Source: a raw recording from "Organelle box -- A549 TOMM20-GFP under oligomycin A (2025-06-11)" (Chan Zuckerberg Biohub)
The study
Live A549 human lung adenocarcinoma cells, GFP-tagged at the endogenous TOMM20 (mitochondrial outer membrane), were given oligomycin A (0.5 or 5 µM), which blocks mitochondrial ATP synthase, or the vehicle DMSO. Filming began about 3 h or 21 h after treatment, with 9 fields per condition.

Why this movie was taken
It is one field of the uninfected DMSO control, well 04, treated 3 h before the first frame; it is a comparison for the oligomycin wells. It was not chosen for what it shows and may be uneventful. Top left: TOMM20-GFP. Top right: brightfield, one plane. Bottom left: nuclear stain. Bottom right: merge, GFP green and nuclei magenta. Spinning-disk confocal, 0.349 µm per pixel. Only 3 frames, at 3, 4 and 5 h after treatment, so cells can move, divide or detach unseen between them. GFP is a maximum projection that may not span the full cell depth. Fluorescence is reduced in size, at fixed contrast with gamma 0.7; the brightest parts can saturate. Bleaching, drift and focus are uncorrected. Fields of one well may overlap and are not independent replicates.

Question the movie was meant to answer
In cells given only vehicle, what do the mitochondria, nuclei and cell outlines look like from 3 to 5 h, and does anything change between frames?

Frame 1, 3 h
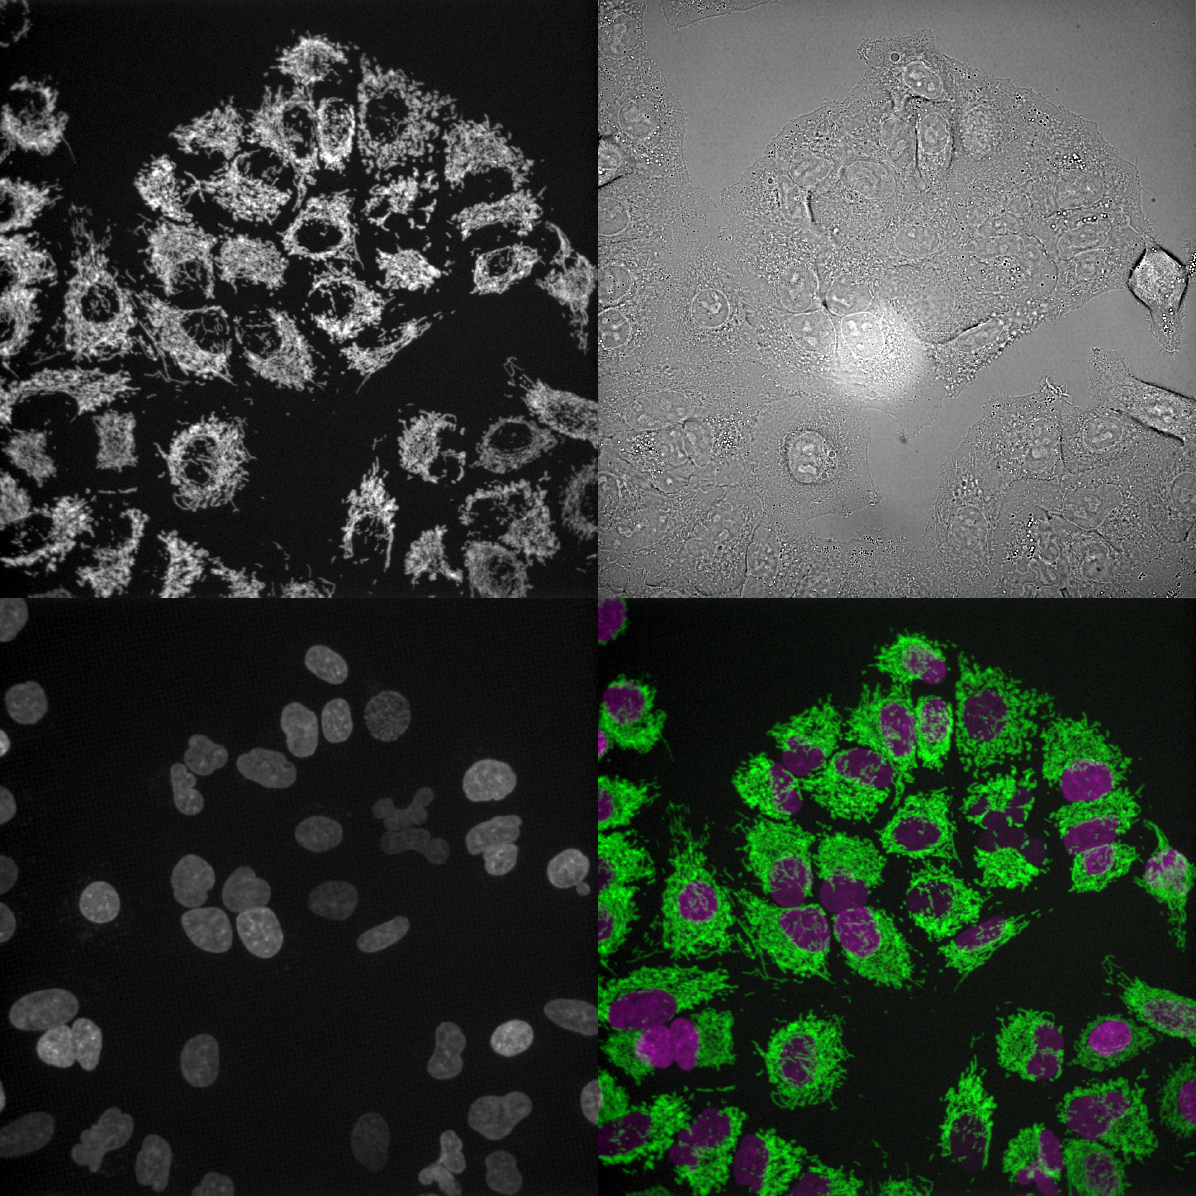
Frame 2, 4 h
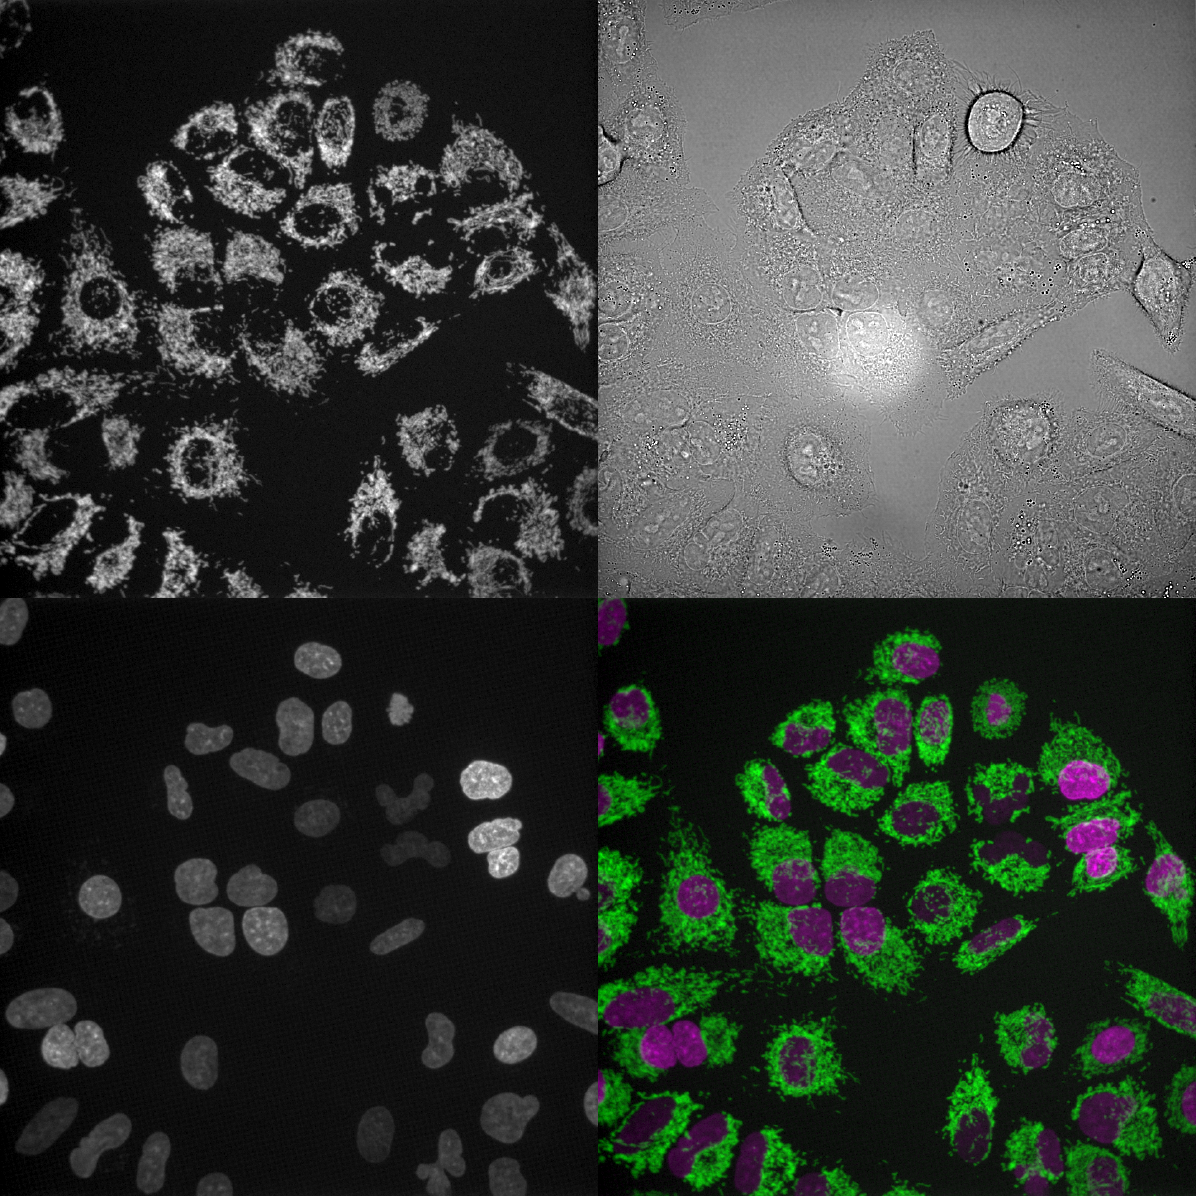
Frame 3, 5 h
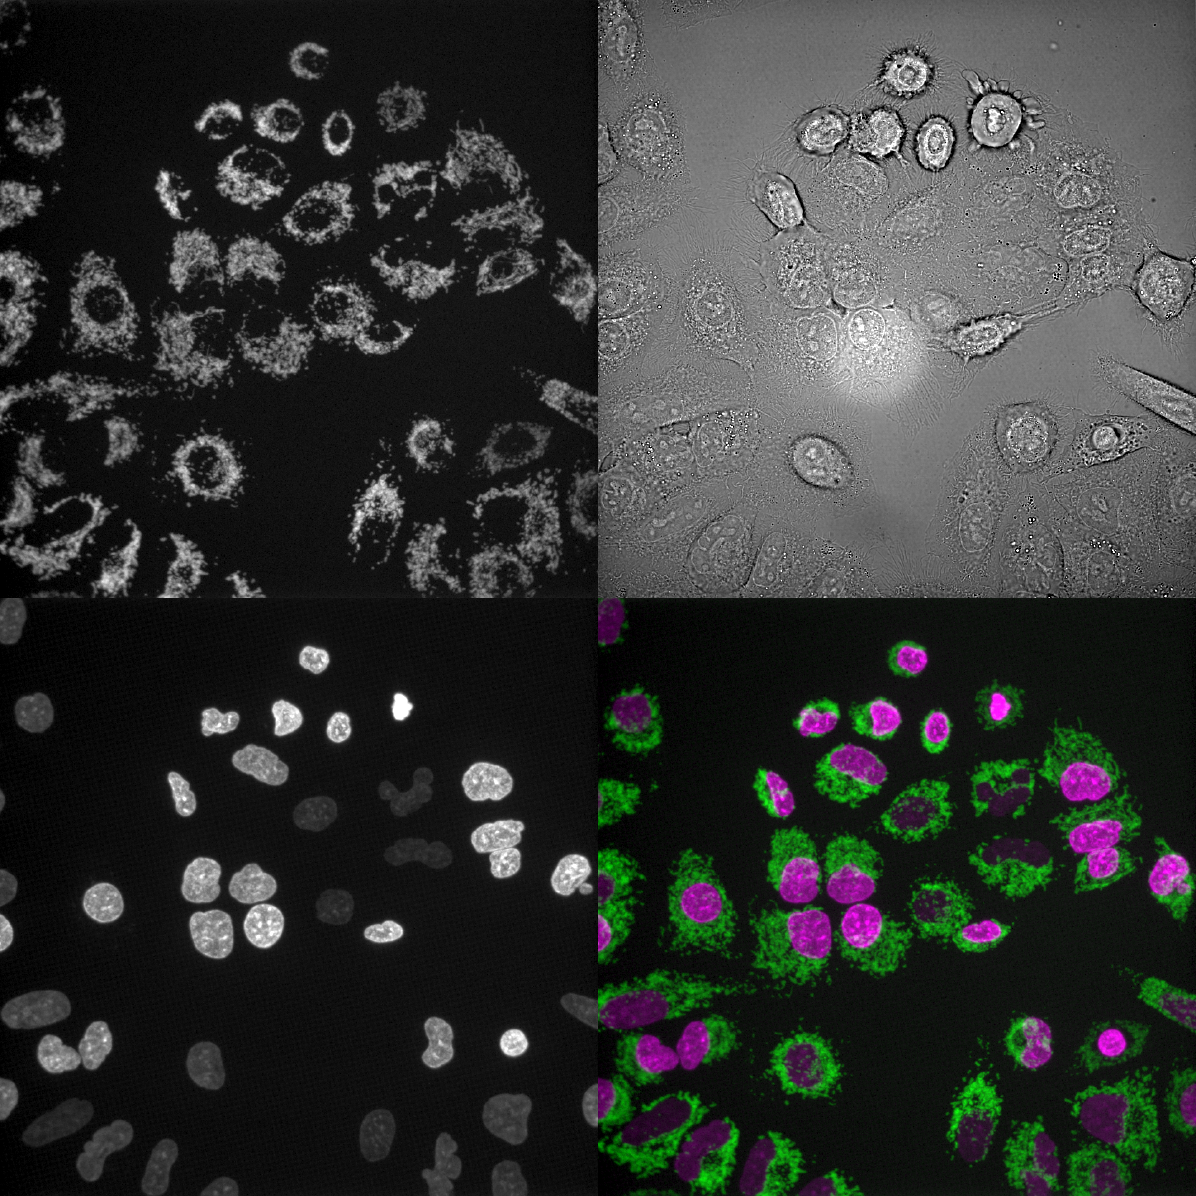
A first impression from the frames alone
Neighbouring cells gain nuclear dye in cohorts, with two apparent classes of non-gainer. Seen: three right-flank nuclei brighten together by 4 h. The central four and the top and left edge cells brighten between 4 and 5 h. The lobed pair and two rounder nuclei are the faintest from 3 h and stay faint although they sit among gainers. Many cells along the lower and left margins start with moderate stain yet change little. Starting stain therefore does not predict gain by itself. Known: A549 cultures contain cells that export Hoechst-type dyes through ABC transporters such as ABCG2. Inference: the persistently faint cells may be strong exporters, perhaps related by descent, while the marginal cells may have had less light or stress. The grouping would then reflect both inherited transport state and local dose. The dye's identity is not given.

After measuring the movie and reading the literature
Nuclear dye gain tracks overlapping camera fields
In vehicle-treated control cells the nuclear stain brightens in patches; in sister views of the same well, 22 of 25 nuclei lying where camera fields overlap (so photographed twice per round) brightened, against 27 of 66 elsewhere, and faint nuclei, which stayed faint here, mostly brightened in those overlaps.

The first reader saw correctly. In this vehicle-control field, two measured right-flank nuclei more than double their mean stain by 4 h, all four central nuclei rise about threefold between 4 and 5 h, and top and left-edge nuclei rise three- to fivefold while shrinking. Three of three measured faint island nuclei stay at x0.8-1.0. Integrated stain rises too, so condensation inflates the effect without creating it.

What could not be tested: this field overlaps none of the three I opened, so its own exposure map is unknown. There is no single-exposure control, efflux inhibitor, named dye or second well with known overlap. Causes in the main movie are therefore inferred.

Sister fields give the best evidence. Two pairs of fields share cells, which were photographed twice per round. Counting each nucleus once, 22 of 25 in known overlap gained more than 1.5-fold, against 27 of 66 elsewhere, from equal starting stain. Moving the overlap shape at random over the mosaic leaves p 0.004 for mean gain, but only 0.047 for integrated gain and 0.052 for GFP loss. Flat nuclei of stable area show the same direction. Light dose is thus the leading explanation of the cohorts in this well. Against it, 27 nuclei outside known overlap also gained, 19 of them counted from 002001, where integrated gain did not differ by overlap. They may lie in overlaps I could not see.

The non-gainers are harder. Low dose suits many margin cells. The island cells' GFP loss falls within that of gaining neighbours, so some cell property probably matters. A fixed exporter class is not shown: in known overlap, five of six faint nuclei rose x3.8-6.2, plain to the eye, while none of nine outside it reached x1.5. Faint cells may simply need more light. In the oligomycin field, however, dim nuclei mostly stayed dim (rho 0.50), which favours a lasting property.

Descent has little support. Clustering falls to p 0.062 within zones of the main field, though it persists in 002000. Published A549 clones from either ABCG2 class regrew both (PMC5113006).

Images are processed: gamma, fixed contrast, hourly frames, projected GFP, and reduction in size. Gamma was undone and one nucleus saturates. Projection and rounding can alter GFP, and condensation alters mean stain; neither explains the integrated rise of the central four. Nuclei filmed in two fields gave the same gain (13 pairs, r 1.00).

No paper accompanies the record, and my searches found no report of dye gain at field overlaps. This control appears light-affected and is a poor unstressed baseline.

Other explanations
1. Island faint cells have a higher light threshold, or are less stressed because they hold less dye: about 50% for those cells. For: faint nuclei (start below 21) gained in 5 of 6 cases in known overlap but 0 of 9 outside it; measured island cells look flat while gainers round. Against: small numbers, one well; island cells' GFP loss (0.39-0.65 remaining) falls within that of gaining neighbours (0.26-0.71), so their dose looks no lower. Efflux could itself be the reason for the threshold.
2. Fixed strong exporters (ABCG2-like): about 15-20%. For: A549 has a dye-exporting fraction; in the oligomycin field dim nuclei mostly stayed dim (start-gain rho 0.50, p 0.005). Against: 5 of 6 faint nuclei in known overlap rose x3.8-6.2, visible by eye. The negative start-gain correlation there (rho -0.65) is largely a ratio effect: the absolute rise is unrelated to start (rho -0.07, p 0.74), and I no longer use it. Untested: inhibitor, dye identity.
3. Shared descent: about 10%. For: clustering persists within strata in 002000 (p 0.023). Against: weak in the main field (p 0.062), lineage not filmed, and published A549 clones regrew both classes.
4. Local culture difference that happens to coincide with overlap: about 15%. The random-shift test makes it less likely, not excluded, in one well.
5. Focus, condensation or projection alone: below 10%. Condensation clearly contributes to mean stain, but integrated stain also rises.
6. Vehicle effect: no untreated well to test it.

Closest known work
Nearest: PMC5113006 (passages read). Same: A549, uneven Hoechst 33342 staining, ABCG2. It found a side population of 2-20%, a staining continuum, and clones from high or low ABCG2 cells regrowing both. Differs: flow cytometry with inhibitor; the passages read have no imaging-light dose or spatial pattern.
PMC11468280 (passages read): Hoechst live imaging; says phototoxic effects cannot be excluded above 4x objectives. Differs: no gain at field overlaps in passages read.
PMC3599614 (passages read): repeated Hoechst imaging of neurons, no toxicity over 6 h; partly against general Hoechst light damage.
PMC8718804 and PMC11853634 (not opened; abstracts): light-altered PC3 motility and light-altered mitochondria.
Left as new: only the count linking dye gain to field overlap in this dataset, which is a technical effect.

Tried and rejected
- Matching the main field to three same-well fields: no consistent offset. A regular grid does not fit the offsets found (inference).
- A rectangle scan in the main movie explained 36% of gain variance but was chosen after seeing the data; not used as proof.
- First overlap test stopped on a code error after the map was drawn, rerun with duplicates, then unique nuclei, then against a spatial null, which weakened every p value.
- GFP loss as a dose meter is imperfect: in shrunken nuclei (area ratio 0.4-0.8) it did not differ by overlap (0.50 v 0.56, p 0.18), though gain did (p 0.023). Gain versus GFP within movies: rho -0.38, -0.27, -0.48, -0.14.
- Start stain as a general predictor: rho 0.37, -0.30, -0.10, 0.08 in the four same-well fields, 0.09 in DMSO 21 h, 0.50 in oligomycin.
- Negative start-gain relation in overlap: rejected as largely a ratio effect.
- Integrated ratios of nuclei merged in frame 1 (lobed pair, right-flank pair, lower-left pairs): discarded.

